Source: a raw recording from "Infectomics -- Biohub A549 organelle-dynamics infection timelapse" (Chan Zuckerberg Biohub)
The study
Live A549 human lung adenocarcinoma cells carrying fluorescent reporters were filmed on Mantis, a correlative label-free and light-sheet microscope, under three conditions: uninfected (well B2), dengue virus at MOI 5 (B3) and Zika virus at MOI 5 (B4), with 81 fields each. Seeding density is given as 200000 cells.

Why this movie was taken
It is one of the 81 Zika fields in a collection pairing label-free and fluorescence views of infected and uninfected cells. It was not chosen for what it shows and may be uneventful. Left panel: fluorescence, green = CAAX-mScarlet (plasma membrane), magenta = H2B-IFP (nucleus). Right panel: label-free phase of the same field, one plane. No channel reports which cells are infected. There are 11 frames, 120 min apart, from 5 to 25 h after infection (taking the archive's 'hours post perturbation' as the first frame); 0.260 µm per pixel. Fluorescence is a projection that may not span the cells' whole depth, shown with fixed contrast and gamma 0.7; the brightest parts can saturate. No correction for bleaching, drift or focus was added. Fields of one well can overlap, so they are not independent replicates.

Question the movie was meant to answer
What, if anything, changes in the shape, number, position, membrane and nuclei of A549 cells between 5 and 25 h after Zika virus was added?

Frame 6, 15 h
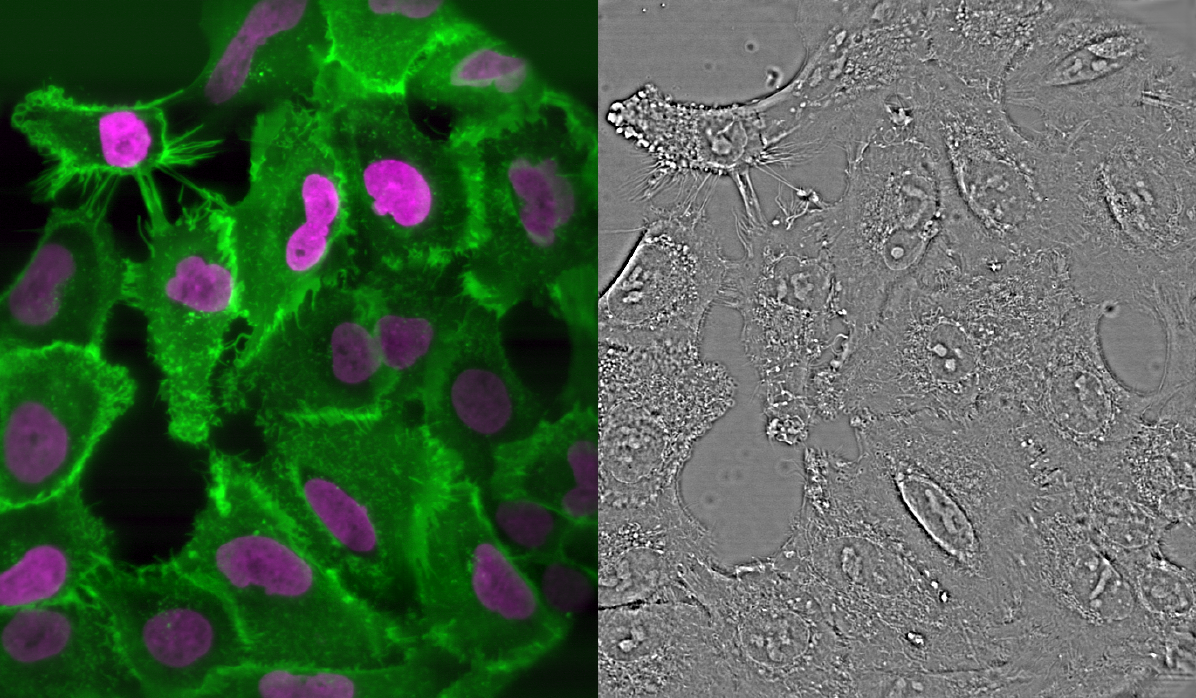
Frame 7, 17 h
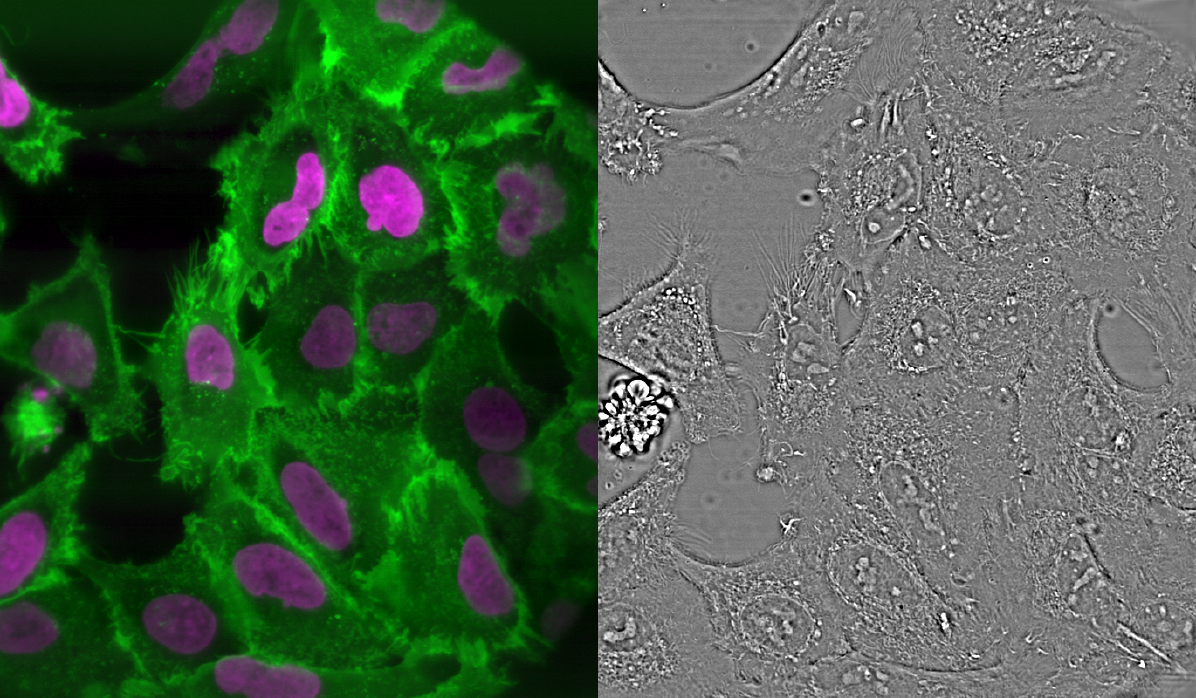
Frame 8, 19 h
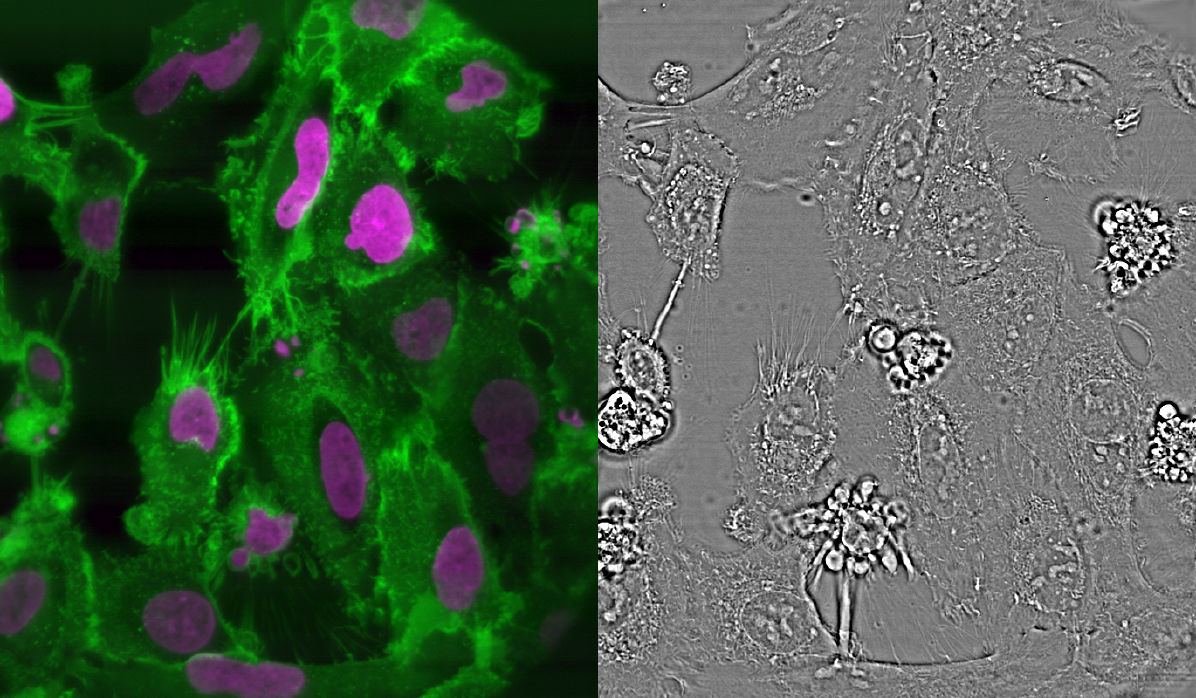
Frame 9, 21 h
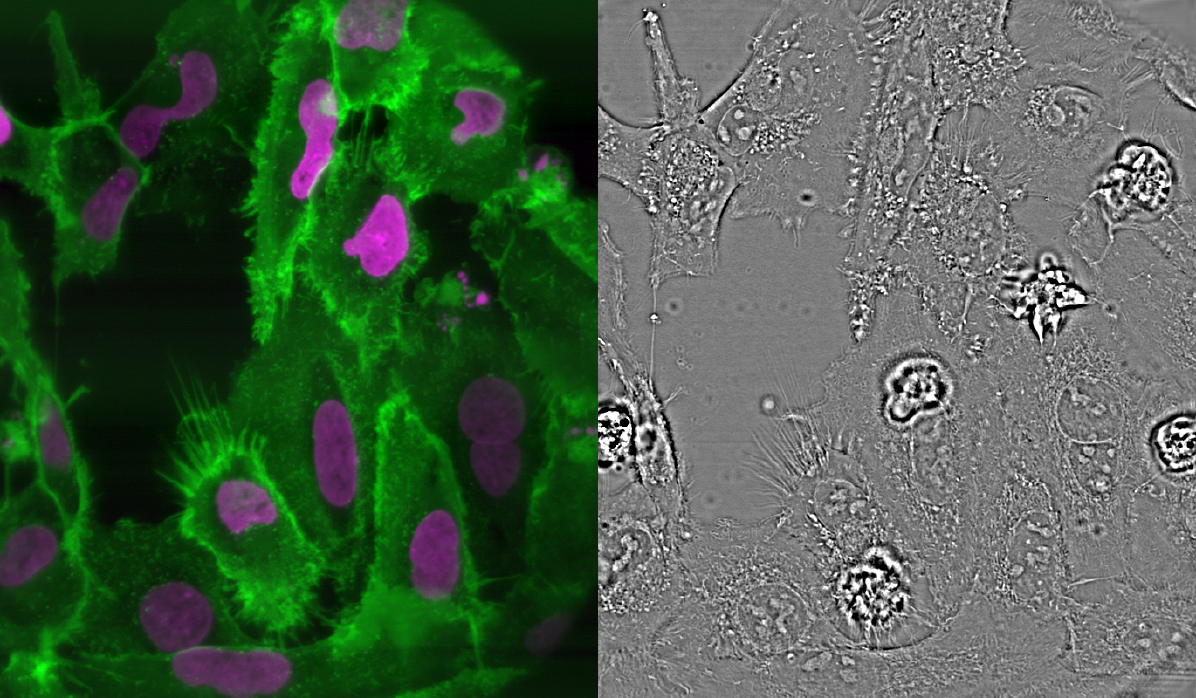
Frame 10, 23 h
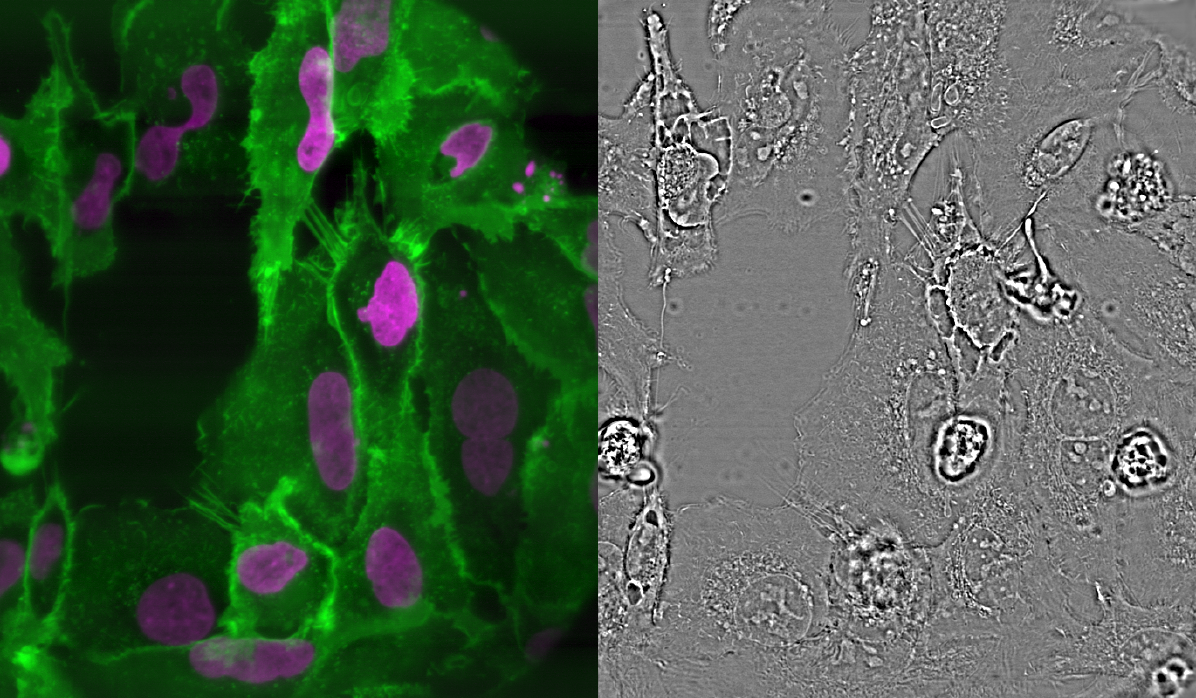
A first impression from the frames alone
Short burst of scattered deaths, then a pause while neighbours stay motile. Seen: no corpse from 5 to 15 h, one at 17 h, at least five more by 19 h, one more by 21 h, and no clear new death at 23 or 25 h. The first corpses are scattered rather than spreading outward from one site. The survivors keep ruffling and crawling. From the notes, three uninfected fields show no bleb clusters and two other Zika fields show fewer or later ones. At MOI 5 nearly every cell should meet virus, so a partial wave followed by a pause is not what uniform progression predicts. Inference: the burst could reflect a subset with early or productive infection, cell-cycle state, or interferon-protected survivors. It precedes the roughly 24 h rounding cited in the notes.

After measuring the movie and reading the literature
Scattered cell deaths begin hours after Zika
In one Zika-treated field seven of about 22 lung cells blebbed and broke up between 17 and 21 hours, five of them in one two-hour gap, but the burst and pause did not recur in either of two other Zika fields, so staggered cell death is the simpler reading and its link to the virus is untested here.

What could not be tested comes first. No channel shows infection, caspase activity or interferon response, each condition has one well, and I could open only five other movies. The field-level link to virus is not significant: 2 of 3 Zika fields show clear deaths against 0 of 2 uninfected (P 0.40). I have lowered my confidence in a viral cause accordingly.

The first reader's counts hold. Seven of about 22 cells break up: one by 17 h, five more by 19 h and one more by 21 h, with none clear before or after. Five of the seven leave H2B fragments. Of the other two, one is at the field edge, and one loses its nucleus from the projection while a neighbour appears to crawl into its place, which could be mistaken for recovery. A separate count of small H2B bodies jumps from 3 to 14 at 19 h, supporting the timing. The blebbing and fragmentation look apoptotic. Corpses persist, and live neighbours crawl around them. The end of the wave rests on looking, since the phase detector also picks up outlined live cells at 23 and 25 h.

The burst and pause are weaker than they look. Under a flat rate from 15 h the burst has P 0.023 and the pause P 0.028, but the field was noticed because of them. Without the two edge deaths these become 0.29 and 0.08. In a second Zika field about one, three and three cells die at 21, 23 and 25 h, with no pause; a third has no clear death. Pooling the two fields with deaths gives 1, 5, 2, 3, 3, compatible with a flat rate (P 0.60). Against my reading, the two fields do differ in timing (P 0.005, post hoc, cells not independent), so local synchrony stays open. Scatter is compatible with the data, but with seven deaths a modest cluster would be missed. In the dengue field one or two phase bleb clusters appear late, without H2B fragments to confirm them.

The expectation of uniform progression at high MOI is not what is published. In live A549 cells at MOI 10 a Zika protease reporter comes on at about 9.5 to 12.5 h in example cells, and over half of positive cells die within the next 16 h, while negative neighbours mostly live (PMC5850402). Bulk impedance in A549 falls from about 24 h. Staggered deaths from 17 h fit both. Interferon protection is possible in A549 but nothing here tests it.

Conclusion: real deaths of a known kind, with a burst and pause seen in one field of three.

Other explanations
1. Well, culture, light or position effect, not virus (about 20%). For: one well per condition; field contrast P 0.40; one Zika field shows no clear death. Against: two uninfected fields filmed the same way show no bleb clusters.
2. Real local synchrony within a field (about 15%). For: between-field timing P 0.005; burst P 0.023. Against: the field was chosen for its cluster; burst P 0.29 without edge deaths; pooled P 0.60.
3. A real pause from interferon-protected or uninfected survivors (about 5%). For: A549 cells make RIG-I-dependent interferon after Zika; pause P 0.028. Against: P 0.08 with interior deaths only; no pause in 001002; no readout.
4. Mistaken corpses. Mitoses do occur, also in uninfected fields at 23-25 h, and were separated by chromatin shape. E, without fragments, could be a recovery or a detachment; dropping it leaves 6.

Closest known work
Nearest: PMC5850402 (opened; passages in checks, figures not seen). Live A549 at MOI 10 with a Zika protease reporter. Same: individual deaths scored by morphology in Zika-infected A549; reporter-negative neighbours mostly live. Reporter from 9.5 h (PR) or 8 h (DAK); over 50% of positive cells die within 16 h of it, about 80% by 40 h. Differs: infection reported there; 10 min frames; no burst or pause in the passages read.
PMC9431523 (opened): A549 impedance falls from about 24 h after Zika MR766 and reaches baseline near 60 h; a population readout.
PMC7349056 (opened): RIG-I knockout A549 die by apoptosis with blebbing after Zika, wild-type largely protected at low MOI over days; different dose and times.
Left as new: only the burst and pause in one field, which did not repeat.

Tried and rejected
Lower phase threshold: caught ruffles and edges, so a stricter one was used. Clustering and H2B brightness: nothing detected. H2B fragments as a check: agree in the two Zika fields with deaths, but do not confirm the dengue phase clusters. Bleaching: magenta 99th percentile falls gradually from 226 to 172. Drift of about 20 px per frame or less, no repeated or spliced frame seen.
Could processing make it? Projection: it may omit raised corpses, so loss of a nucleus alone (E, F) is weak evidence; fragments in A, B, C, D, G are not explained by it. Phase is one plane, so corpses off-plane can be missed, which could thin the 23-25 h count. Two-hour frames lump deaths spread over up to 2 h. Excerpting: a small field picked for its deaths exaggerates a burst. A check gave pictures but printed no numbers; the measurement was rerun as a check. Zika fields 003003 and 004000 and uninfected 001004 not opened (limit reached).

